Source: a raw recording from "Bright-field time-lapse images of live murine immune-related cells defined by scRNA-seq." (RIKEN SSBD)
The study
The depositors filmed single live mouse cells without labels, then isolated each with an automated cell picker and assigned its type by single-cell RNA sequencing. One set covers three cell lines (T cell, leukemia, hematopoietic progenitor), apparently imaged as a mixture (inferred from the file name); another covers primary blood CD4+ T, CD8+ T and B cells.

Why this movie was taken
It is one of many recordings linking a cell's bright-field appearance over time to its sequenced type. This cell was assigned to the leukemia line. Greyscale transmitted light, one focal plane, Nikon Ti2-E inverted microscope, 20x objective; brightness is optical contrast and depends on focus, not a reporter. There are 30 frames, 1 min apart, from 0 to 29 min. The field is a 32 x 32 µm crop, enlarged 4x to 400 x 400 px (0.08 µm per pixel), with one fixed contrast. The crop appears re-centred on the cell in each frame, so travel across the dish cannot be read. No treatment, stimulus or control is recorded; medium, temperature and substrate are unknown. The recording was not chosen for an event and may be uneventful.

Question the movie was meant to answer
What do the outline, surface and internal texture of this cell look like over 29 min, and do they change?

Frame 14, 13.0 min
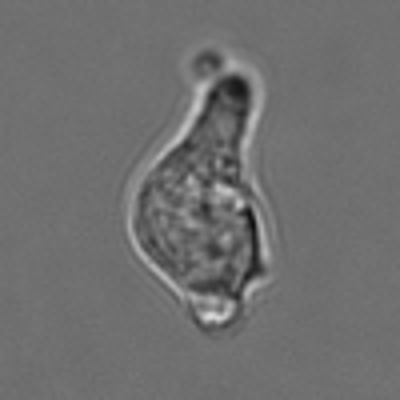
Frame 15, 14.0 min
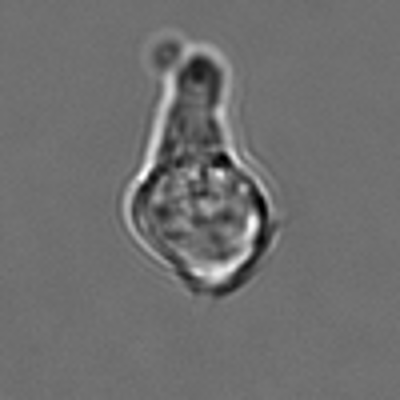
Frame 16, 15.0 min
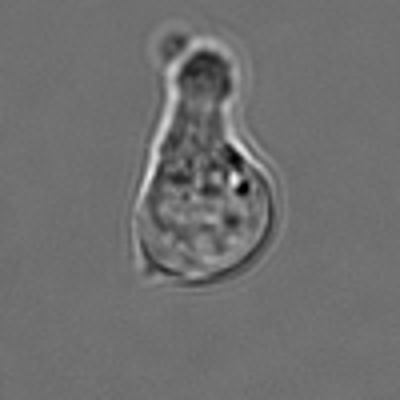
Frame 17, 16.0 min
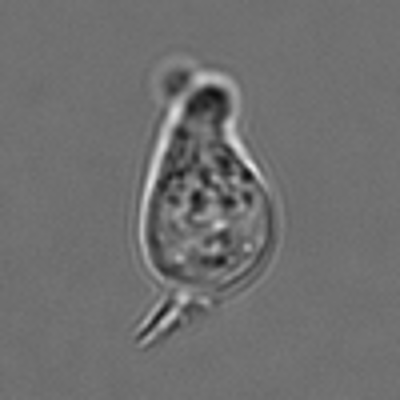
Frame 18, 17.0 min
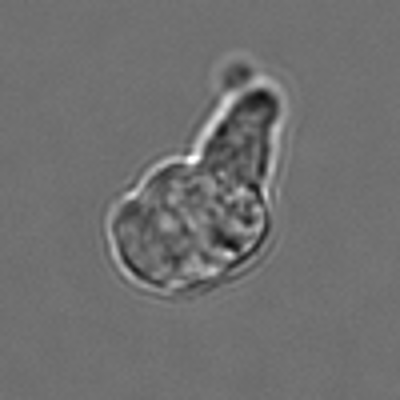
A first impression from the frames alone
Front activity appears to sweep around the cell margin from one flank to the other over about 5 min. Frames: a bulge with a bright inner crescent sits on the flank away from the round body at 12 min. A dense crease stays there at 13 min while a cap forms at the front. The thick reversed rim spans that flank and the front at 14 min. A small flap appears at the opposite corner at 15 min, a straight process beside it at 16 min, and a thick lobe on that side at 17 min. The notes treat these as separate protrusions, but their order suits one disturbance moving along the cortex. The round body stays on the same side of the rear tip from 12 to 17 min, which argues against a large roll of the whole cell. Established: laterally travelling actin or contraction waves occur in other motile cells. Inference: this front may relocate by a travelling wave rather than by independent restarts. Six frames of changing shape make this tentative.

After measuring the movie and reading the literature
Jumping front protrusions, not a demonstrated travelling wave
The front of this crawling mouse leukemia cell puts out short-lived bumps at changing places, and although a five-minute stretch runs roughly from one side to the other, pictures taken once a minute show no more order than chance would give and cannot rule out a faster wave.

First, what could not be tested: frames are 1 min apart in one plane, without labels. Fast waves, rolling in depth and any cortical mechanism are out of reach, and an irregular slow sweep could escape the tests.

The cell is a polarised leukemia cell with a lasting tail and an active front. The structures the reader listed are visible in 6 of 6 frames. In angles about the cell axis, protrusions sit at -36, -23 and -25 degrees at 11-13 min, then +51 and +33 at 15-16 min. Activity was thus first on one flank and later on the other, but the move is one jump across a frame without a defined protrusion. At 17 min the lobe coincides with a 26 degree swing of the cell axis.

If one bump travelled, each frame should match the last one shifted in the travel direction. In the claimed window the match peaks at -10 degrees, the wrong side. A regular sweep would be detected essentially every time; with missing or irregular steps power falls to 0.45-0.86. The reversed rim drifts the claimed way for five of six frames, then returns to the starting flank.

The order is also expected by chance. It gives p = 0.033 for a window chosen beforehand, but half of random 30-frame series contain such a run. Over the whole movie, shuffles match the best ordered run in 64-75%, and the strongest directional window has corrected P = 0.44.

Some results point the other way. Windows starting at 3-8 min look more sweep-like than the reported one. Protrusion sites are not memoryless: successive frames share sites in this cell (P = 0.05) and clearly in plate12_17. In plate12_17 a same-sense run over 3-10 min reaches P = 0.004-0.04 at two thresholds but vanishes at three others and in the shift test. One plate8_80 window reaches P = 0.02. I treat these as leads.

The round body does not exclude rotation: it moves from above the tip to its left at 12 min and back at about 17-20. Rim contrast also shifts generally after about 11 min.

Two of five other movies, both leukemia, show brief relocating protrusions; none shows a robust sweep. The record contains no such analysis and no paper was found. The nearest paper I opened describes protrusive activity moving along the Dictyostelium edge at 21 µm/min or more and persisting for seconds, which would be aliased here.

Conclusion: brief protrusions at changing sites are seen. A regular five-minute wave is not supported. Whether sites restart independently or are linked by fast waves is untested.

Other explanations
(1) One slow cortical wave crossing the front in 5 min (about 22 degrees/min): about 5%. For: hand order rho 0.89; rim centroids drift the right way for five of six frames. Against: one 75 degree jump makes the move; no positive-shift peak, where a regular sweep would be detected essentially always (power 1.0); rim back at the start at 17 min.
(2) Fast lateral waves aliased at 1 min: about 15%. For: a known kind in other motile cells; some sweep-like runs here and in plate12_17. Against: no test is possible at this frame rate.
(3) Roll, tilt or focus change as the main cause: about 10%, and a likely contributor. For: the round body moves from above the tip to its left at 12 min and back above it at about 17-20; the axis swings 26 degrees; front rim contrast shifts generally after about 11 min. Against: the protrusions change form between frames, so they are not one rigid feature. The single plane cannot decide.

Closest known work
Nearest opened: PMC3305346 (passages), Driscoll et al. 2012, Dictyostelium. Same: protrusive activity shifts along the leading edge. Differs: seconds-scale sampling; lateral speed at least 21 µm/min, ballistic for about 8 s and caged by about 20 s. Left as new by this movie: nothing demonstrated.
PMC10332813 (opened in passages): review; lateral protrusion waves known in keratocytes, Dictyostelium and fibroblasts, actin waves in neutrophils, dendritic cells and T cells. Differs: mostly faster or fluorescence imaging.
PMC7380942 (opened, passages not informative; abstract): Rho/Rac oscillations drive front protrusion and retraction.
PMC3914813 (abstract only): transient lamellipodia appear and retract; protrusions can travel along the perimeter.
PMC5762918 (abstract only): fast cortical waves in immune cells.

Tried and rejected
Tight segmentation broke up faint flaps; closing added. Rim reversal as tracer: returns to the start at 17 min. 17 min lobe as a protrusion: axis swing, no residual. Round body as rotation reference: it moves around the tip. plate12_17 as a repeat: depends on threshold, drops 7 min as too small, and spans a jump of about 60 degrees; by eye it is a broad front, then a bleb, then a spike on another side.

Could processing make it? The crop is re-centred, so whole-cell shifts are lost but angles about the cell are not directly altered. Upscaling does not create angular order. One plane and 1 min sampling can create apparent travel (tilt, aliasing), and choosing 6 of 30 frames can create apparent order. The outline includes halo and sometimes the round body. Not testable here: fast waves, 3D roll, F-actin or myosin.

